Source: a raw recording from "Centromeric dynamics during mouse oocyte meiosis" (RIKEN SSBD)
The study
A collection of confocal time-lapses of mouse oocytes in meiosis, made to follow SUMO, PIAS ligases, Sgo2 and PP2A at centromeres, and centromeric cohesion.

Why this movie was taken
It is one of several recordings comparing dominant-negative PIAS tethered to kinetochores (through CENP-C) by a cleavable or a non-cleavable Rec8 fragment; the presumed reason is that cleavage of the linker would free PIAS(dn) from its tether. This oocyte expresses the version named non-cleavable, mNeonGreen-PIAS(dn)-Rec8f(nc)-CENP-C. Left: fluorescence, maximum projection of 10 planes 2.6 µm apart; green is the mNeonGreen fusion, magenta is H2B-mCherry (chromosomes). Right: transmitted light, middle plane only. 0.119 µm per pixel, each field 30 µm wide. 161 frames about 5.86 min apart, 0 to 937.1 min; the stage at time 0 is not recorded. Whole-field jumps are probably the microscope re-centring on the chromosomes. Images are smoothed, gamma 0.8, with one fixed contrast per channel, so weak green may be mostly background; bleaching is uncorrected, projection hides depth, and 2 missing frames are black.

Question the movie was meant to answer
With PIAS(dn) on a non-cleavable kinetochore tether, where and when is the fusion detectable, and how do the chromosomes behave over the recording?

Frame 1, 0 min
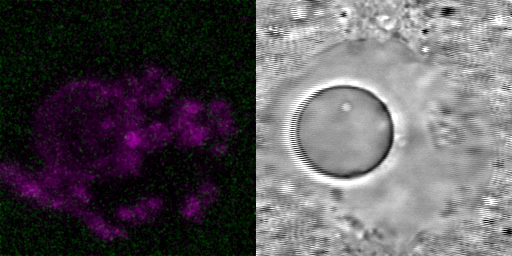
This mouse oocyte is still arrested in prophase I, with its nucleus, the germinal vesicle, intact: smooth nucleoplasm meets granular cytoplasm at a clear boundary and surrounds one large, compact nucleolus about 11 µm across. H2B-mCherry shows chromatin as loose, diffuse clumps, with a faint partial rim around the nucleolus and a brighter focus beside it, perhaps clustered pericentromeric heterochromatin. Individual bivalents cannot be resolved, so condensation for division has not visibly begun.

In mouse oocytes generally, Cdk1 activation dissolves this envelope; chromosomes condense, a spindle captures their kinetochores, and separase cleaves Rec8 cohesin along the arms at anaphase I. Sgo2–PP2A keeps centromeric Rec8 dephosphorylated and so protected, holding sister chromatids together until meiosis II.

The experiment uses CENP-C to place dominant-negative PIAS, presumably an inhibitor of local SUMO ligation, at kinetochores. Its Rec8 linker is named non-cleavable, so separase should leave the tether intact, and the fusion would be expected to stay at kinetochores through anaphase I if the oocyte gets that far.

For now mNeonGreen gives only scattered speckle, similar inside and outside the nucleus, with no convincing centromeric spots. The fusion may be scarce, not yet translated, or too dispersed to detect.

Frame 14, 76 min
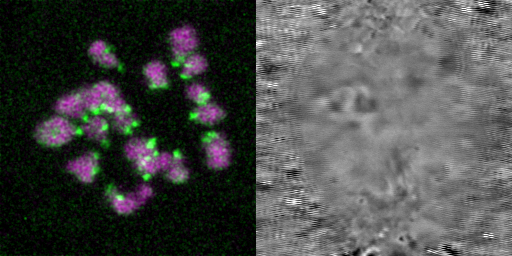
The oocyte has resumed meiosis. The nucleolus and sharp nuclear boundary persist at 35 min, when chromatin is already thinning into sharper strands; by 41 min both are gone. The H2B-mCherry rim around the nucleolus has given way to a solid chromatin clump, so the nucleolus has not merely left the transmitted-light plane. Cdk1 activation probably drives this germinal vesicle breakdown. Chromosomes brighten and draw in first as crowded, chain-like groups, then become mostly separate bodies, probably bivalents, though some still overlap.

The fusion becomes detectable as the nucleus breaks down: absent at 35 min, faint on chromatin at 41 min, clear from 47 min and strengthening until about 70 min. It forms compact foci, often paired, at chromosome edges and ends. Mouse centromeres lie near chromosome ends, so this fits CENP-C targeting to kinetochores. Breakdown may have admitted a diffuse cytoplasmic pool, and the continued brightening suggests ongoing loading, from that pool or from new translation.

By 76 min, chromosomes surround a clearer centre, with many foci facing inward. This could be early arrangement around a forming spindle, but microtubules are unlabelled.

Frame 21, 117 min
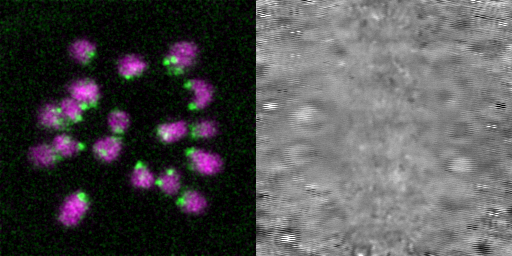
The oocyte is in early prometaphase I, and its bivalents are separating from one another while their kinetochores keep facing the interior of the group. The large clump on one flank breaks up mainly between 94 and 105 min. By 117 min roughly 18 rounded, compact bodies can be told apart, close to the 20 bivalents of a mouse oocyte, with some still overlapping in projection. The group stays about 22 µm across, so chromosomes are redistributing within it rather than the whole set expanding.

The fusion remains in discrete foci, mostly on inward-facing edges. One curved bivalent points foci at both ends inward, so its homologous kinetochores do not look pulled toward opposite poles, and no metaphase plate has formed. In mouse oocytes generally, microtubules growing from many organizing centres push chromosome arms outward before stable end-on attachment; that probably happens here. Some foci look weaker, but bleaching or depth could explain this.

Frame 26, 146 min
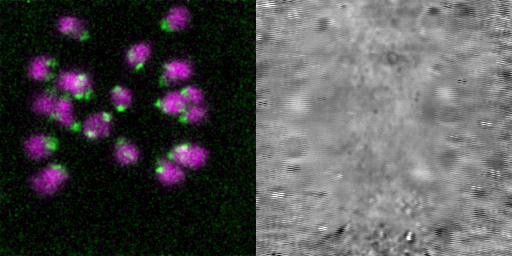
The oocyte remains in prometaphase I. Its bivalents are shifting places without congressing, and the group still spans about 22 µm around an open interior with no metaphase plate. Bivalents on the two flanks draw nearer to their neighbours: one outlying bivalent closes from roughly 7 to 4 µm from the next, though projection hides any separation in depth.

Most outer bivalents still point their fusion foci inward. Two bivalents in the interior of the projected group differ, with foci at opposite ends: one by 123 min, its neighbour clearly by 129 min, and both still at 146 min. Their homologous kinetochores may be starting to face opposite poles, but without labelled microtubules or clear stretching this could simply be a changed viewing angle. In mouse oocytes generally, bivalents gather around the young spindle before biorienting through repeated attachment and correction; these modest movements fit that.

The fusion stays in discrete foci with no obvious spread along arms, so tethered PIAS(dn) has not visibly left kinetochores. Anaphase has not begun, so separase has not yet tested the linker.

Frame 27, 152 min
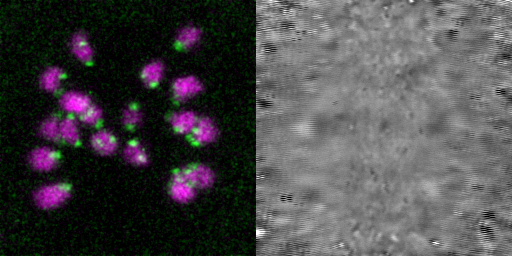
The oocyte remains in prometaphase I, but bivalents inside the group are now changing position and orientation faster than the outer ones. One interior bivalent moves about 2 µm closer to its neighbour, from roughly 6.4 to 4.4 µm, and turns so that its fusion foci sit at opposite ends; at 146 min one of them lay over its middle. That neighbour keeps opposed foci, which now project beyond its chromatin about 2.5 µm apart. This strengthens the case that its homologous kinetochores face opposite poles, perhaps under early tension, though the separation has hardly grown.

The other bivalent noted earlier as having opposed foci now shows them closer together, down from about 2.8 to 1.5 µm. It has probably tilted, so its apparent biorientation was either transient or a matter of viewing angle.

Most outer bivalents still point kinetochores inward, the group still spans 22 µm, and no plate has formed. Kinetochore microtubules are probably attaching and being corrected one bivalent at a time. The fusion stays in kinetochore-like foci.

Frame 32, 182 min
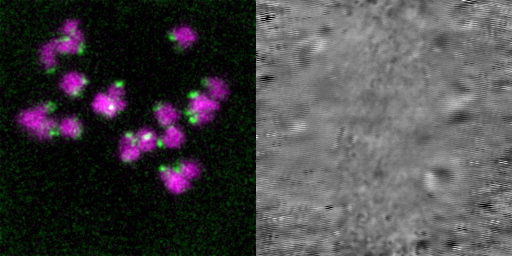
The oocyte is still in prometaphase I, but its bivalents are now rearranging as a group. Interior bivalents draw into a loose chain between the flanks by 164 min, and one bivalent moves inward from the edge between 164 and 170 min. Two bivalents on one flank, about 4.6 µm apart at 152 min, come to overlap by 176 min. The chain bends into an arch, then breaks into clusters by 182 min, so it was not a stable metaphase plate. In mouse oocytes generally, bivalents gather into a belt around the young spindle before biorienting; this may be such a belt seen obliquely, on a spindle that is still forming or turning.

The bivalent that seemed to be coming under tension does not stretch: its foci stay 2.3–2.7 µm apart until 164 min, then its outer focus becomes hard to find. The earlier case for biorientation is therefore weaker.

Many flank bivalents, including one lone outlier, still point fusion foci inward. The fusion remains kinetochore-like, and homologues have not separated.

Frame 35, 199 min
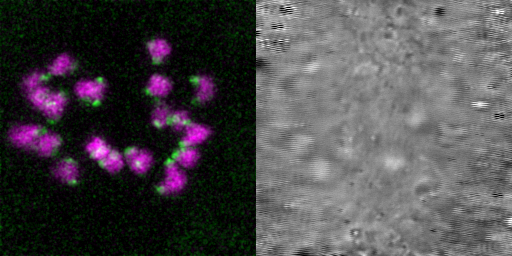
The oocyte remains in prometaphase I, and its bivalents are clearing the middle of the group and settling around an open centre. The interior clusters come apart by 187 min, but one bright bivalent stays near the centre until 193 min. It has apparently moved almost 4 µm relative to its neighbours by 199 min, joining the row along one side. On the opposite flank, bivalents spread into a curved chain that reaches toward the former outlier, leaving a clear space about 8 µm across.

This supports the belt idea better than the short-lived interior chain did: bivalents probably sit around a young spindle that excludes them from its core, although rotation in depth could add to the effect.

Many foci still face this space. One bivalent has foci about 2.8 µm apart at two corners of its inward side, which does not establish biorientation. No plate has formed, and the fusion remains in discrete kinetochore-like foci.

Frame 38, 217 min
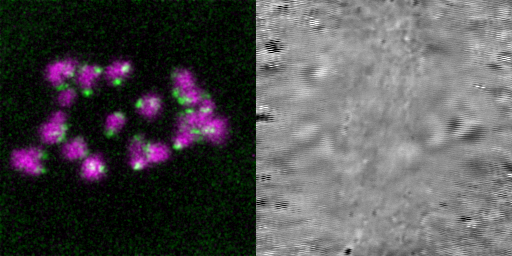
The oocyte is still in prometaphase I, and its bivalents keep swapping places without forming a plate. The row along one side breaks up by 205 min, and bivalents then occupy the formerly clear centre; two sit there at 217 min. One of them has probably moved inward nearly 3 µm from beside the opposite row since 211 min, while another interior bivalent has apparently rejoined the edge. The earlier claim that the spindle core excludes bivalents is therefore weaker, although these two could lie above or below a spindle in projection.

Bivalents on one flank pack into a dense cluster by 211 min. The group narrows from about 18 to 15 µm in one direction but stays roughly 25 µm long, through partial gathering or a tilt.

The smaller interior bivalent has fusion foci at opposite ends, about 2.4 µm apart, but shows no clear stretch, so biorientation remains unproven. Many edge bivalents still point kinetochores inward, and the fusion stays in discrete foci.

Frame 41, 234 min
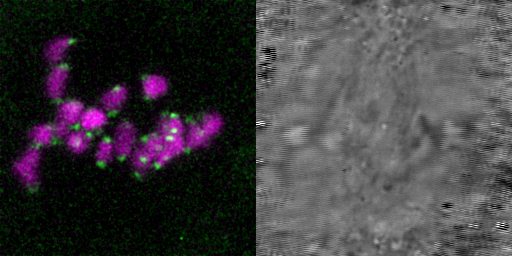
The oocyte is still in prometaphase I, but its bivalents are beginning to congress, closing the open centre and collecting into an irregular band. The dense flank cluster breaks up by 223 min, and a smaller bivalent splits off with fusion foci at its opposite ends. By 234 min most chromosomes lie in a belt about 24 µm long, with one bivalent to one side and two trailing from an end, so this is not yet a metaphase plate.

The smaller interior bivalent now makes a better case for biorientation: its foci separate from about 2.4 to 3 µm by 223 min and stay that far apart while it shifts among its neighbours. Another reaches a similar separation along nearly the same direction by 234 min. A shared axis across the belt suggests that a bipolar spindle is now pulling homologous kinetochores apart, though tilting in depth could contribute. The lone rounded bivalent keeps both visible foci on one side.

Homologues remain joined, and the fusion stays at kinetochore-like foci.

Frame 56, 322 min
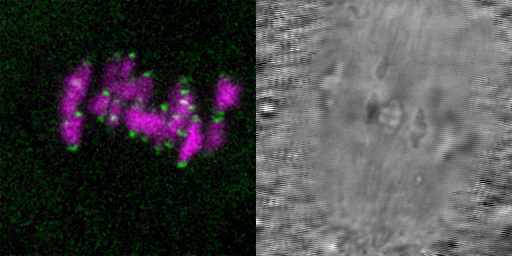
The bivalents are now biorienting on what is very probably a bipolar spindle, though the oocyte is still in prometaphase I. By 246 min, many carry fusion foci at opposite ends along one shared axis, roughly across the belt. Several then lengthen: clear focus pairs go from about 3 µm apart at 234 min to 4–4.5 µm at 246 min and 5–6 µm from 264 min onward. Tilting alone would not readily lengthen so many in parallel, so opposed microtubule pulling resisted by chiasmata and arm cohesion is the best explanation. Faint striations near this axis in transmitted light also fit a spindle.

Alignment lags behind. The lone bivalent joins the belt, but one bivalent lies toward a pole at 264 min, with the group more compact again by 281 min. At 322 min, bivalents still sit end to end at both flanks, making the band about 21 µm long and up to 13 µm deep. Attachment correction probably continues.

The fusion stays at kinetochore-like foci, and homologues have not separated.

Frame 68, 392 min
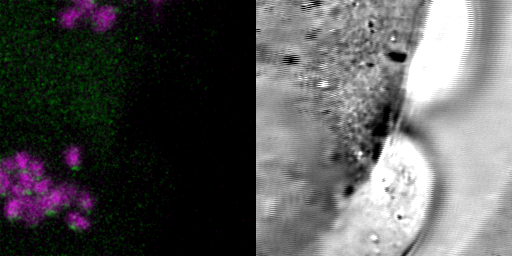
The oocyte has entered anaphase I: homologous chromosomes are still joined at 381 min, part by 387 min, and by 392 min form two groups at least 20 µm apart. At 387 min the stretched bivalents have broken into many smaller, rounded bodies, spread about 17 µm along the spindle axis instead of about 12 µm, with fusion foci leading at many outer edges as kinetochores are pulled poleward. By 392 min one group lies mostly outside the field. Such a fast, complete split implies that APC/C has released separase, which cut arm cohesin.

Before this, bivalents stayed stretched along a shared axis with foci at their ends. The band shortened from about 21 to 17 µm but kept its depth near 12 µm, with bivalents still staggered, so anaphase began without a tidy single-layered plate. One body trails the visible group toward the other set, perhaps a late-moving chromosome.

A clear bulge in the cell edge beside the visible group may be early polar body formation, although no chromosomes lie inside it yet.

Fusion foci remain on the separated chromosomes but lose nearly half their strength between 381 and 392 min, while H2B-mCherry drops by only about a sixth. Survival fits an intact tether, but oocytes carrying the cleavable version also keep dimmed foci at this stage, so it cannot show that the linker resisted separase. Partial loss or depth could explain the dimming.

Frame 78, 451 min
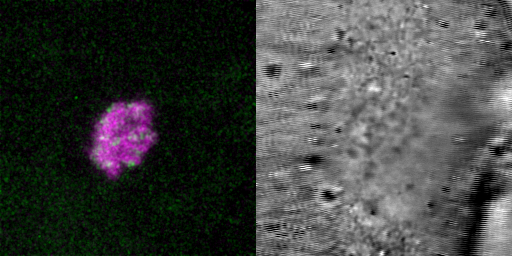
The oocyte is finishing anaphase I and probably dividing: a deep cleft runs into the cell edge between the two chromosome sets, as a polar-body furrow would. The set in view lies on one side of this cleft at 398–404 min and apparently on the other at 410–416 min, so re-centring has probably switched which set is followed. From 410 min the cleft reaches more than 10 µm inward. Because only one set is in view at a time, its entry into a polar body cannot yet be confirmed.

The chromosomes draw together and stay condensed, fitting telophase I or the short passage to meiosis II. At 404 min their bodies are still distinct in a loose group at least 11 µm across; at 410–416 min they surround a gap. By 422 min they form a crowded, rounded mass about 9 by 10 µm, whose projected area then shrinks by about a fifth. Late spindle forces and chromosome clustering probably do this, though an end-on view could add to the crowding. No isolated laggard remains in view, a second spindle is not evident, and no re-formed nucleus is visible.

Fusion foci persist on the mass about an hour after separation, and some are clearer than at 392 min, so wholesale loss from kinetochores is unlikely. Packing of foci as the set compacts probably contributes to this recovery, which oocytes with the cleavable version also show; it is not specific evidence for an uncut tether.

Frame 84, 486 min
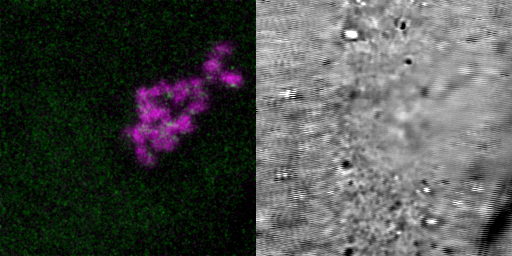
The oocyte is probably going straight from meiosis I into prometaphase II: its condensed chromosome mass loosens and spreads without any nucleus re-forming. The mass is still compact at 457 min, opens at one end by 463 min and draws out from about 9 to 15 µm long by 469 min. A smaller group begins to separate from one end at 474 min and is largely distinct by 480 min. By 486 min three bodies lie apart, while the rest surround small gaps in a set about 17 µm long. Rotation might explain some lengthening, but not the new gaps.

A second spindle probably pushes and pulls the chromosomes apart. The granule-poor cytoplasm beside them could hold it, but microtubules are unlabelled. This is not clearly anaphase; lost sister cohesion is possible, but chromatids cannot be counted.

The fusion remains in discrete foci throughout, including at 486 min. They fade gradually as the set spreads, losing about a third of their strength between 463 and 486 min but staying well above noise. Less overlap between neighbouring foci probably explains much of this; some true loss is possible.

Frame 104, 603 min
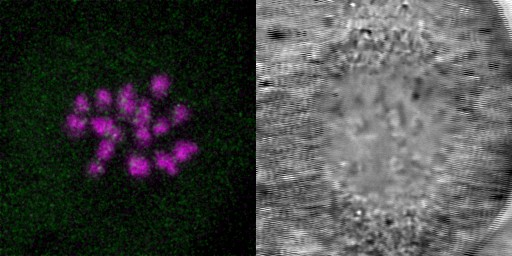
The oocyte is in meiosis II: its chromosomes scatter into separate bodies across a second spindle, and no nucleus re-forms. Loose clusters at 504 min are mostly resolved by 545 min. At 603 min about 16–18 compact bodies lie across some 15 by 12 µm, nearer to 20 sister-chromatid pairs than to 40 single chromatids. Sister cohesion therefore seems largely intact, although overlap prevents a firm count.

By 603 min the cytoplasm around them has a rounded granule-poor zone about 15 µm across, probably the spindle region. This could be prometaphase II or a metaphase II plate seen end-on; microtubules would be needed to decide.

At 527 and 562–568 min, H2B-labelled chromatin lies beyond the deep cleft in the oocyte edge, so the other chromosome set very probably went into a first polar body. This supports reading the earlier cleft as cytokinesis.

Weak fusion foci stay detectable at every time from 492 to 603 min, slightly clearer among central chromosomes near 545–551 min. Their strength is about twice the background noise and roughly half that just before anaphase I, with no abrupt loss by 603 min. The fusion therefore stays at kinetochore-like sites as the meiosis II spindle forms.

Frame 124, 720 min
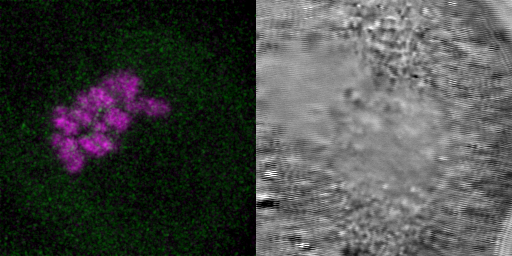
The oocyte remains in meiosis II, and its chromosomes are closing into a band, probably an untidy metaphase II plate coming into oblique view. They stay in a rounded set about 14 µm across until 644 min, crowd together from 662 min, and by 720 min form a band about 14 by 8 µm. The granule-poor zone now extends roughly across this band, where a spindle axis would lie. Congression, a turning spindle, or both could therefore explain the narrowing, and overlap no longer permits a chromosome count.

One chromosome stands apart from 679 min, nearly 5 µm from its nearest neighbour at 703 min, with a faint fusion focus facing the group. By 720 min it meets the band, so its kinetochore may have led it back by microtubule attachment.

Fusion foci fade further from about 668 min and are at their weakest through 720 min, yet still exceed background noise, so some fusion probably remains at kinetochores. Bleaching and the turning of the spindle in depth could account for the fading. No anaphase II has begun.

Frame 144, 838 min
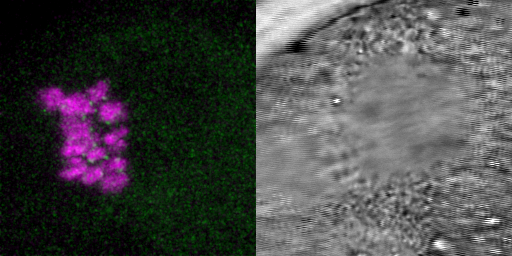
The oocyte has built a recognisable metaphase II spindle and is holding its chromosomes there, with no anaphase II. By 779 min they form a side-on band about 13 by 7 µm between two smooth, granule-poor half-spindles, together over 25 µm long, with striations running across the band. This supports the plate suggested at 720 min. One chromosome lying apart at 738 min is back by 761 min, so kinetochore attachment is probably still recovering stragglers.

The plate stays untidy. Many chromosomes lengthen along the spindle axis at 779–820 min, but they sit in staggered tiers, and by 838 min one protrudes toward a pole. This loosening brings no directed split into two sets. In mouse eggs generally, Emi2 restrains APC/C at this stage.

Fusion foci are more readily seen, several lying between neighbouring bodies at 838 min. These could be sister centromeres still joined, with arms pointing outward, or simply neighbouring chromosomes; cohesion cannot be scored. Either way, tethered PIAS(dn) persists.

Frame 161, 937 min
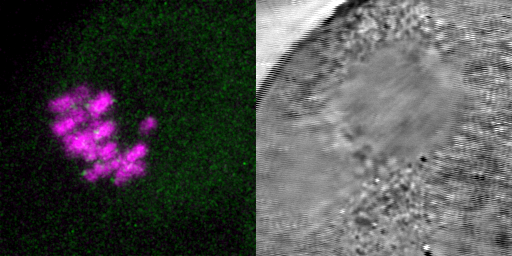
The oocyte stays arrested in meiosis II to the end of the recording, on a persisting spindle whose plate never becomes tidy. Its chromosomes loosen reversibly: by 873–902 min they spread into two or three tiers along the spindle axis, about 10–12 µm deep, with gaps between them. By 937 min most have drawn back into a tighter band, so this was not anaphase II. The band and spindle striations turn together, but the oocyte edge turns too, so much of this may be whole-cell rotation.

Kinetochore attachment still looks imperfect. One chromosome apart at 855 min apparently rejoins by 873 min. A small body then leaves the band by 914 min and remains in a half-spindle at 925, 931 and 937 min, about 3.5 µm out at the end, so it is a lasting straggler rather than a brief flicker. It could be a single chromatid, hinting at weakened cohesion, or a chromosome seen end-on or partly outside the imaged depth.

Faint fusion foci remain between chromosomes and at some ends. The fusion is therefore detectable at kinetochore-like sites from nuclear breakdown through anaphase I into meiosis II arrest. A non-cleavable linker would do this, but oocytes carrying the cleavable version can also hold foci into meiosis II, so persistence does not show that the linker went uncut.

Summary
This mouse oocyte passes through meiosis I and arrests in meiosis II, while a CENP-C fragment probably anchors PIAS(dn) at its kinetochores. The nucleus is intact at 0 min. It breaks down between 35 and 41 min, probably through Cdk1 activation, as chromatin condenses into bivalents. In prometaphase I, bivalents mostly point kinetochores inward (152 min), probably around a young spindle. They gather into a belt by 234 min, as in other mouse oocytes (PMC12457643), and from 246 min many stretch along a shared axis, as expected when opposed microtubule pulling is resisted by chiasmata and arm cohesion.

Homologues are joined at 381 min and parted by 387 min, implying separase cleavage of arm cohesin, although bivalents are still staggered. A deep cleft then probably cuts between the sets, and one set very probably enters a polar body. The other compacts by 422 min, then spreads without re-forming a nucleus (463–486 min). A recognisable metaphase II spindle holds it by 779 min. The plate loosens and tightens until 937 min without anaphase II, consistent with Emi2 restraining APC/C.

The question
The movie answers this partly. The fusion is undetectable at 0 and 35 min, faint at 41 min and clear from 47 min, as foci at chromosome edges and ends. Foci are strongest from about 70 to 123 min, fall gradually to roughly half by 381 min, and nearly halve again across anaphase I. They remain detectable in meiosis II, weakest near 668–720 min and somewhat clearer by 838–937 min. mNeonGreen is presumably on the PIAS side of the linker, so foci after anaphase I fit an uncut tether. In three oocytes carrying the cleavable version, however, foci also dim to about half and persist after anaphase I. Persistence alone therefore does not show that this linker resisted separase. Bleaching and depth leave partial loss open.

Chromosomes biorient, separate and arrest in meiosis II, with imperfect alignment both times. Without a kinetochore marker or an untethered control, the recording cannot show that PIAS(dn) causes this or that SUMOylation falls.

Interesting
1. Anaphase I starts about 5.8 h after nuclear breakdown, with bivalents still staggered. PIAS(dn) might weaken the checkpoint, but the meiosis I checkpoint responds only weakly to a few misaligned bivalents (PMC3898714). Two other non-cleavable oocytes took about 5.2 and 7.5 h and two cleavable ones about 6.1 and 6.9 h, so no timing difference is evident. The observation is firm; the cause is uncertain. Kinetochore tracks and Mad2 in uninjected controls would test it.

2. The metaphase II plate repeatedly loosens into tiers, and a small body sits in one half-spindle from about 914 to 937 min. Weak centromeric cohesion or faulty attachment could explain this. Scattered chromosomes in meiosis II also appear in other non-cleavable oocytes and in a cleavable one, so this is not unique to the non-cleavable linker. Confidence is moderate for the instability and low for a single chromatid. Spreads with kinetochore counts, plus Sgo2 and PP2A staining, would distinguish these; cold-stable microtubules would test attachment.

3. Fusion foci dim sharply at anaphase I, faster than the earlier slow decline, while H2B-mCherry drops much less. Bleaching alone does not readily explain a fall within two frames. Because both linker versions show it, a general change is likelier than linker cleavage: weaker CENP-C binding at anaphase, or movement in depth. Confidence in a biological change is low. Finer z-stacks normalised to a second kinetochore marker, bleaching controls and FRAP would test it.

